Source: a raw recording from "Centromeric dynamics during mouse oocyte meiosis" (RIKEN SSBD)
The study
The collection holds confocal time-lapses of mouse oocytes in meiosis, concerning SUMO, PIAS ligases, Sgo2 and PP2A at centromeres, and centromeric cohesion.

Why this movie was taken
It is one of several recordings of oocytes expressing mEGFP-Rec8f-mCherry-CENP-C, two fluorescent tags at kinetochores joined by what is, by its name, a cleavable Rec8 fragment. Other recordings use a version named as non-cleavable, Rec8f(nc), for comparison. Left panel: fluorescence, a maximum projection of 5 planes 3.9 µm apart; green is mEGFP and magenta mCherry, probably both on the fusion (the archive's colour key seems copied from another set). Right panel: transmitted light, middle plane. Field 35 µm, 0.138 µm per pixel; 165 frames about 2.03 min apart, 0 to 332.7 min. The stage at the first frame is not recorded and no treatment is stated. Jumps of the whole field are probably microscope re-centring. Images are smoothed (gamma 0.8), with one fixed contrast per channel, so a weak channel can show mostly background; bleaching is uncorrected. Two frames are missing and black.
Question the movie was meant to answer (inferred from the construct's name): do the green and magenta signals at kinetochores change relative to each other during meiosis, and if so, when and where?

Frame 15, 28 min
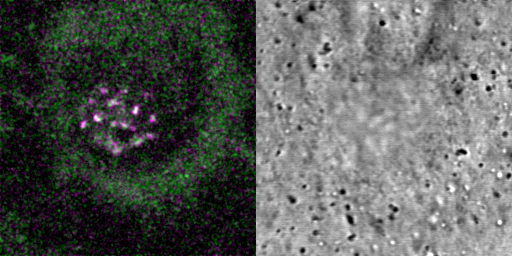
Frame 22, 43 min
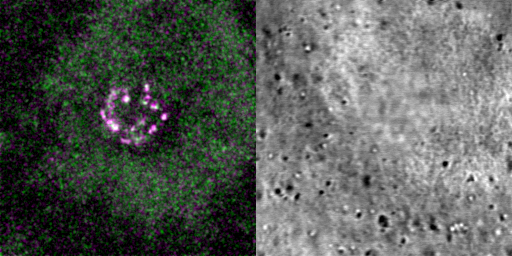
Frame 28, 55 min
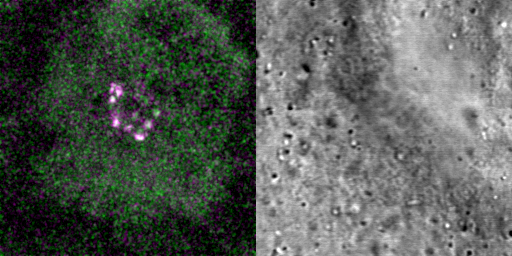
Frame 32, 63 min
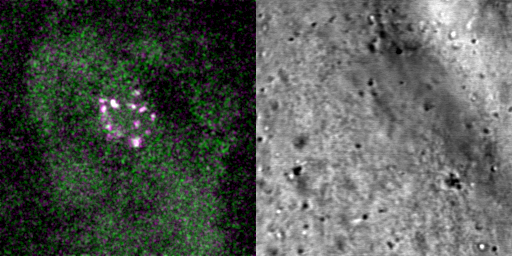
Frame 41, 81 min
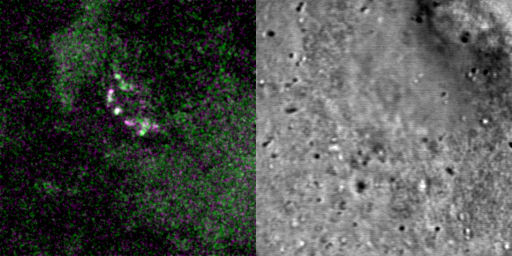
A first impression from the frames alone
MEGFP returns to kinetochores after meiosis I. Foci that favour mCherry at 43 to 63 min look balanced or mEGFP-rich by 75 to 85 min, and the notes measure the balance rising from about 0.75 to about 1.0, with mEGFP itself rising. A cut molecule cannot regain mEGFP, so intact fusion probably loads onto kinetochores, or cut fusion leaves selectively, or both. As mCherry falls over the same period, departure of cut molecules may contribute as much as new loading. Such turnover of a CENP-C-anchored protein within about 20 to 30 min would also mean that the sensor's floor underestimates total cutting.

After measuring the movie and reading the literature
Cut kinetochore sensor regains balance after meiosis I
In three of three dividing mouse eggs, a kinetochore marker that loses its green half as chromosomes first separate regains its colour balance within about an hour, and in one of them green clearly increases, suggesting that uncut copies load onto the chromosomes.

At anaphase I the protease separase cuts cohesin so that homologous chromosomes part. This oocyte carries a test protein held at kinetochores by CENP-C, with mCherry on the anchored side and mEGFP beyond a Rec8 fragment; cutting should release green and leave magenta. The first reader thought green comes back. The decisive tests, photobleaching and a translation block, cannot be run here, so what follows on mechanism is inference.

The balance does come back. On the retained chromosomes green/magenta falls from 1.23 to 0.54 at frames 19-26 and climbs to 0.93 by frames 39-44, whatever gamma or spot size is used. The same happens in 3 of 3 cleavable oocytes that divide and in 0 of 2 non-cleavable ones; a cleavable oocyte that does not divide shows no dip. The non-cleavable ratios do wander, by about 10-15%, but the recoveries measure 45-120%.

A returning balance is not yet returning green. In this movie green per focus is flat while mCherry declines, and whole-set green shows only a brief excess that does not last (67, 59, 85, 72). In 160224_L10 green falls, 100 to 80. In both, departure of cut molecules could do most of the work. Only 160210_L9 clearly gains green: foci nearly vanish at frames 41-44 and reappear on the same set by frames 53-62, with whole-set green 23 to 56 while mCherry goes 63 to 68, peaking at 80 between. Green there falls again to 41 by frames 67-71. A maximum projection of widely spaced planes can hide weak foci, so the 2.4-fold figure may be inflated, though projection alone would not explain the balance recovering in all three.

A second clue is non-cleavable 160212_mut_L4, where both tags rise strongly after anaphase, partly over whole chromosomes, and later fall together. Its first frames are focus-limited. The other non-cleavable oocyte suggests a smaller gain. Binding at this stage thus does not seem to require cutting, and molecules also leave.

I judge that new loading contributes to the recovery (about 70%) and is its main cause in all three oocytes (about 45%), with loss of cut molecules as the chief partner and rival. The origin of intact protein, exchange rate, end of separase activity and behaviour of endogenous CENP-C are untested.

The nearest paper opened, PMC12017502, follows a histone-anchored sensor in mouse oocytes and, in passages read, describes cleavage but not a return. Renewed separase inhibition after meiosis I and CENP-C turnover elsewhere are known. What may be new is the recovery at kinetochores between divisions, unless Figure S4A of the unread source paper already reports it. If loading is right, this sensor's lowest balance understates total cutting.

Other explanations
1. Selective loss of cut molecules, no loading. Sufficient for L10 and nearly so for the main movie (2 of 3); cannot produce the green gain in L9. About 15% as sole cause in all; very likely contributes.
2. Focus, depth, packing or the maximum projection. Planes are 3.9 µm apart, and a maximum projection hides weak foci under brighter cytoplasm in other planes, so the green minimum in L9, and hence the x2.4, may be exaggerated. Focus gain acts on both colours, and mCherry rose at most 27% (63 to 80) during the green rise. The non-cleavable movies show ratio stability for equally bright colours; they do not test one very weak channel. About 10% as cause of the absolute gain; under 3% as cause of the whole dip and recovery in 3 of 3.
3. mCherry bleaching or unequal bleaching. Against: undivided 160224_L9 drifts only 0.9 to 1.07 in 540 min, and mut_L3 falls rather than rises. The 0.87 to 0.99 rise in mut_L4 shows that changes of about 14% can occur without cutting; the cleavable recoveries are 45-120%. May contribute to the late overshoot in the main movie.
4. Faster maturation of mEGFP in new fusion. Requires new loading, so is a modifier. In the main movie the surrounding G/M also rises (1.13 at fr 13-18 to 1.4-1.5 by fr 31-43), consistent with a greener pool; in L9 it stays near 1.0 until fr 60 while the foci recover.
5. Rebinding of the released mEGFP-Rec8 piece: not excluded by two-colour imaging. About 5%.

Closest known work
Nearest opened: PMC12017502 (passages read). H2B-anchored Scc1 and Rec8 two-colour separase sensors in mouse oocytes; green/red ratio falls at meiosis I exit. Same logic; histone anchor, and the passages read describe cleavage timing, not a return.
PMC12436617 (passages read): chromosome-bound sensor; cyclin B1-dependent inhibition of separase is needed after anaphase I. No refilling in the passages read.
PMC9656630 (passages read): review; a sensor indicated that separase is inactivated again on entry to meiosis II (citing Nikalayevich 2018, not opened).
PMC8942963 (passages read): FRAP in chicken cells; CENP-C mobile in interphase, much less in mitosis.
PMC10721191 (passages read): CENP-C exchanged at Drosophila oocyte centromeres in prophase I.
Ding et al. 2018: not available.
What is left as new: the return of balance of a kinetochore-anchored sensor between the divisions of mouse oocytes, if Figure S4A of the unread paper does not already report it.

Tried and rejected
Bleaching and display scaling as the cause of the large ratio change: rejected by non-cleavable and undivided movies and by varying gamma and radius, allowing for ratio changes of about 10-15% in the non-cleavable movies. 'mEGFP rises at each focus' in the main movie: not supported. My earlier comparison of main-movie green at 72 with a ceiling of 58: withdrawn as evidence, because the baseline of fr 19-26 is 67 [60-74]. 160224_L9 as a replicate: no anaphase, kept as a bleaching control. Late frames of L9 and L10: not used, as the view switches to the polar-body set. Two listed non-cleavable movies were not opened (limit of five).

